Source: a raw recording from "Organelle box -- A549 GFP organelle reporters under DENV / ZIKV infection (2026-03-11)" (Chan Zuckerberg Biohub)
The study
Live A549 human lung adenocarcinoma cells, each well carrying one GFP-tagged organelle marker, were imaged in 3D every 6 h on a spinning-disk confocal in dengue-infected, Zika-infected and two uninfected replicate wells. The collection allows organelles to be compared across these conditions.

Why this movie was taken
It is one of 9 fields filmed with this marker in the dengue well, C6; it was not chosen for what it shows. Left, in grey: GFP-tagged GOLGA2, a Golgi apparatus marker, as a maximum projection that may not span the cells' whole depth, shown with gamma 0.7; the brightest parts can saturate. Right: one plane of label-free phase, reconstructed from brightfield. Four frames, at 0, 6, 12 and 18 h after the first; filming began a few hours after virus was added, and the dose is not given. Scale 0.353 µm per pixel. No channel reports which cells are infected, and the machine-predicted nucleus and membrane channels are not shown. Cells can move, divide or detach unseen between frames. Bleaching, drift and focus are uncorrected. Fields of one well may overlap and are not independent replicates.

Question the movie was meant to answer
Do the distribution and brightness of the Golgi marker, and the look of the cells in phase, change or stay the same over 18 h in a dengue-exposed well, compared with Zika-exposed and uninfected wells?

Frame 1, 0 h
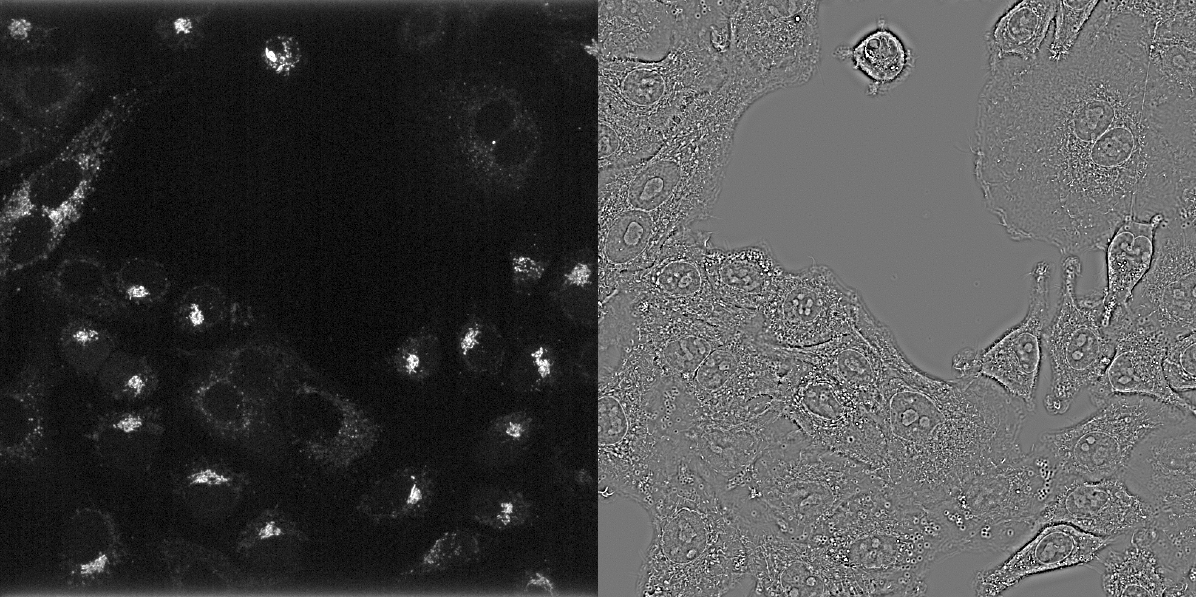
These A549 lung epithelial cells carry tagged GOLGA2 (GM130), a cis-Golgi matrix protein that helps tether incoming vesicles and link stacks into a ribbon. Microtubules and dynein normally gather that ribbon beside the nucleus, near the centrosome, where it receives cargo from the ER. In other work, dengue replicates on remodelled ER membranes, buds into the ER and matures through the Golgi, where furin cleaves prM in the trans-Golgi. The experiment asks whether this burden disturbs Golgi organisation or cell health.

A few hours after virus was added, most cells still keep a compact Golgi: GOLGA2 forms a tight, knotted ribbon on one side of the nucleus. A minority differ. Several broad cells, including a very large binucleate one beside the cell-free gap, carry faint puncta scattered around the nucleus, and an elongated region at the upper left has bright, scattered marker around two nuclei. Their nuclei look intact in phase, which argues against mitotic Golgi disassembly. Infection, unusual cell size or ploidy, stress and uneven tag expression all remain possible, since infected cells are not marked. The sheet is mostly spread and attached; one isolated rounded cell may be dividing, poorly attached or unhealthy. This mixed state is the baseline.

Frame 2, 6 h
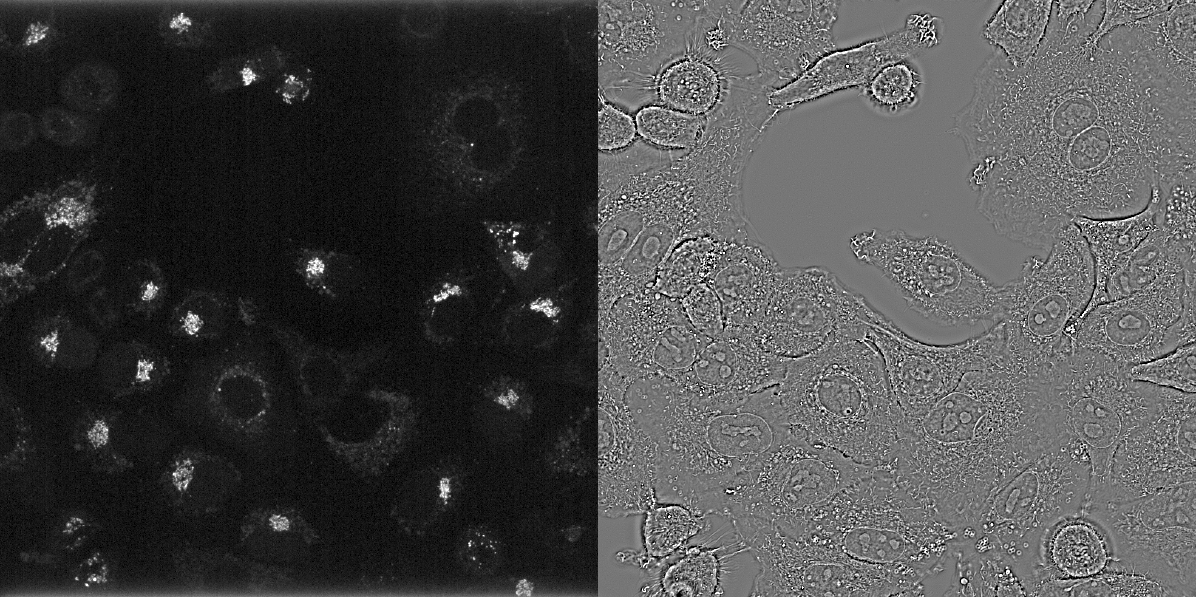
The Golgi ribbon holds up through this interval: most cells still gather GOLGA2 into one compact mass beside the nucleus, with no general shift toward scattering. The dim, dispersed pattern persists in the giant binucleate cell and its broad neighbours, so it looks like a stable state of those cells rather than a spreading effect. The bright binucleate cell at the left now holds more of its marker in a dense cluster, suggesting partial regathering. A triangular cell below the giant cell, probably the one whose Golgi was already loose at 0 h, carries scattered puncta without having rounded up.

Cells are closing the gap. One, probably from its lower right edge, has extended into it with its Golgi on the protruding side of the nucleus, consistent with polarised migration.

More cells are round. At lower left, where one flat cell had a compact ribbon, two rounded cells now lie side by side with broken clusters, fitting a division with the Golgi not yet rebuilt in the daughters. One round cell at lower right has scattered puncta, as in mitosis. Three at upper left show only dim, diffuse marker, but flat cells there were already that dim, so this points to low tag level more than Golgi disassembly; some show retraction fibres. A round cell with broken clusters is still in the gap, possibly the same one as at 0 h, which would be long for mitosis. Early infection-related rounding cannot be excluded.

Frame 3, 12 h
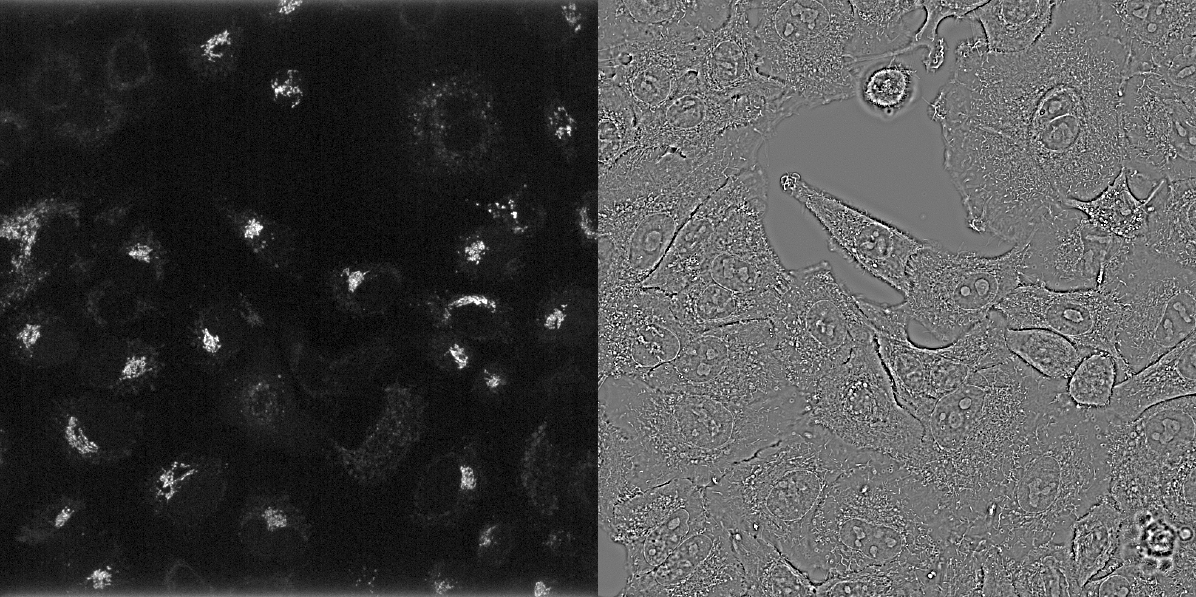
The Golgi still holds together in most cells 12 h in, but its shape is changing. Several compact ribbons have opened into crescents or branching strands along the nucleus, notably in two lower-left cells and one right of centre. These remain connected-looking, so they read as ribbon remodelling, perhaps with cell spreading, rather than fragmentation. The left binucleate cell keeps its densest marker between its nuclei with a looser skirt around them, so its partial regathering has largely held. A flat cell at the right edge has a Golgi broken into separate clumps, while its cytoplasm still looks ordinary in phase.

The cells that rounded have mostly recovered. The lower-left pair has flattened into two adjoining cells, each with its own compact Golgi beside an intact nucleus: this completes a probable division, from one ribbon through scattered clusters to two rebuilt ribbons. The upper-left group has been replaced by flat cells with dim perinuclear GOLGA2, favouring temporary rounding, probably mitotic, over death. Two small adjoining cells at right, each with a compact Golgi, are probably also daughters.

A round cell with broken clusters still sits in the gap, as at 0 and 6 h; if it is one cell, 12 h is far too long for normal mitosis and suggests arrest or poor attachment. The triangular cell at right is now shrunken and spiky, its puncta still scattered. At lower right, near where a round cell lay, a dark, broken-up body suggests a death. Neither can be attributed to dengue from this field alone.

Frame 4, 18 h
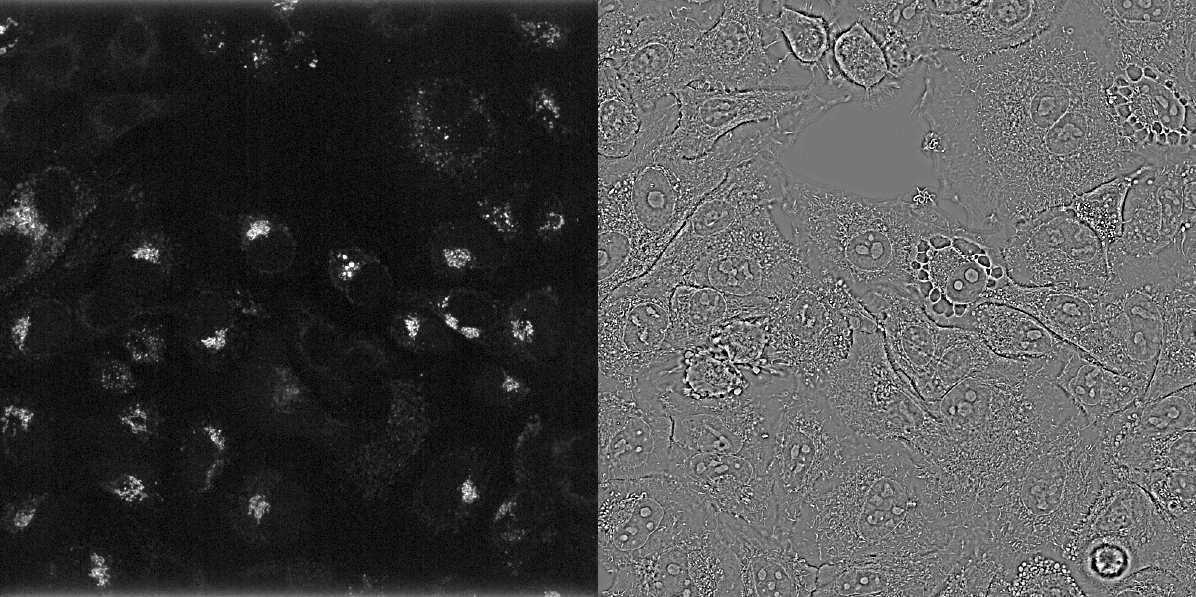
Two cells have developed a new state: large vacuoles, mostly about 3–5 µm across, now enclose the nucleus and the Golgi beside it, in one cell near the gap and one at upper right. Near the gap, what is probably the same cell had a compact Golgi and no vacuoles at 12 h; its GOLGA2 now forms several rounded clumps. The upper-right cell's marker is loose and broken, but what is probably the same cell already had a clumped Golgi at 12 h before vacuoles were visible, so there the Golgi change came first. Vacuoles this large suggest swollen endosomes or ER. In other work Zika causes ER-derived, paraptosis-like vacuolation (PMC7508361), but here dengue, stress or macropinocytosis are all possible.

Division probably continues. Where one lower-left cell had a compact ribbon, two adjoining, ragged-edged cells now carry matching scattered puncta, fitting new daughters before Golgi reassembly. The long-lasting round cell in the gap is gone and two partly rounded cells with broken clusters sit at its border; they may be its daughters after a slow division, or other cells.

The spiky cell survives with dispersed puncta, and the dead-looking body at lower right remains as a dark sphere. The giant cell stays dispersed, its puncta somewhat brighter. Most Golgi remain juxtanuclear and the gap keeps closing, to about 1,200 µm² from about 8,000 at the start. There is no field-wide collapse, but loosely shaped Golgi have grown from about a tenth of bright ones at 0 h to about a third, only partly through division.

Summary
A549 cells gather GOLGA2-bearing cis-Golgi into a ribbon beside the nucleus, normally through microtubules and dynein. Cells take this ribbon apart and rebuild it at division, and reshape it as they spread and migrate.

At 0 h most cells have compact ribbons, while broad cells, including a giant binucleate one, carry dim scattered puncta. By 6 h several cells have rounded up, some with broken Golgi clusters, and a migrating cell has entered the gap. At 12 h a lower-left pair has flattened with two rebuilt ribbons, completing a probable division, and the rounded upper-left group has been replaced by flat cells. Some ribbons now form crescents or branches, and one dark, broken-up body suggests a death.

By 18 h large vacuoles enclose the nucleus and Golgi of two cells; one had a compact Golgi at 12 h, the other an already clumped one. Another lower-left pair is probably newly divided. Most Golgi remain juxtanuclear and the gap has shrunk from about 8,000 to 1,200 µm², so most of the sheet stays attached and active despite virus exposure.

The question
The movie answers this partly. Within this field, the Golgi stays juxtanuclear in most cells, but its shape loosens: open or broken forms rise from about a tenth of bright Golgi at 0 h to about a third at 18 h, including dividing cells. In one other dengue field and one Zika field, loosened forms also tended to be commoner at 18 h than in three uninfected fields, most of which stayed compact. The size of this difference depends on where the Golgi's edge is set, and at the faintest edge it does not separate infected from uninfected fields. It is a lead, not a result. Bright Golgi dim by about 10% over 18 h, and similarly in two uninfected fields, so bleaching is the likelier cause. In other work dengue and Zika expand GM130 staining by 48 h, with GOLGA2 mRNA up at 24 h in BHK-21 cells (PMC8648732); no brightening is seen here.

In phase, rounding is most prominent at 6 h. Perinuclear vacuolation is clear only at 18 h; no comparable cell was seen in the three uninfected fields, though some there carry rings of small bright granules, a different appearance. Uninfected cells also divide, close gaps and occasionally stay round for 12 h. Without an infection marker no change can be assigned to dengue.

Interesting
1. Vacuolation appears between 12 and 18 h in two separate cells, both with altered Golgi, and in one the Golgi had already broken up beforehand. A cell in another dengue field shows a few small dark perinuclear vacuoles and clumped Golgi at 18 h. The cause could be swollen ER, endosomes or macropinosomes. I am confident of the vacuoles, not of their origin. Staining for viral NS3 or dsRNA with ER and LAMP1 markers, and counting vacuolated cells in every well, would test this.

2. The giant binucleate cell keeps a dim, dispersed Golgi for 18 h and also remains spread. Polyploidy, senescence or altered centrosome organisation might weaken ribbon gathering. Low tag expression might only make it look weak: uninfected wells also contain dim cells with little or no visible ribbon. The persistence is clear, the cause a guess. GM130 and pericentrin antibodies, DNA content and β-galactosidase staining in uninfected cells could separate these.

3. The spiky cell near the giant cell had scattered puncta at 6 h, and probably a loose Golgi at 0 h, before it shrank; it survives to 18 h. This may be stress-related Golgi fragmentation without rapid death. Identity across 6 h gaps is only moderately secure. Imaging every 10–15 min with a caspase reporter, followed by viral antigen staining, would test it.

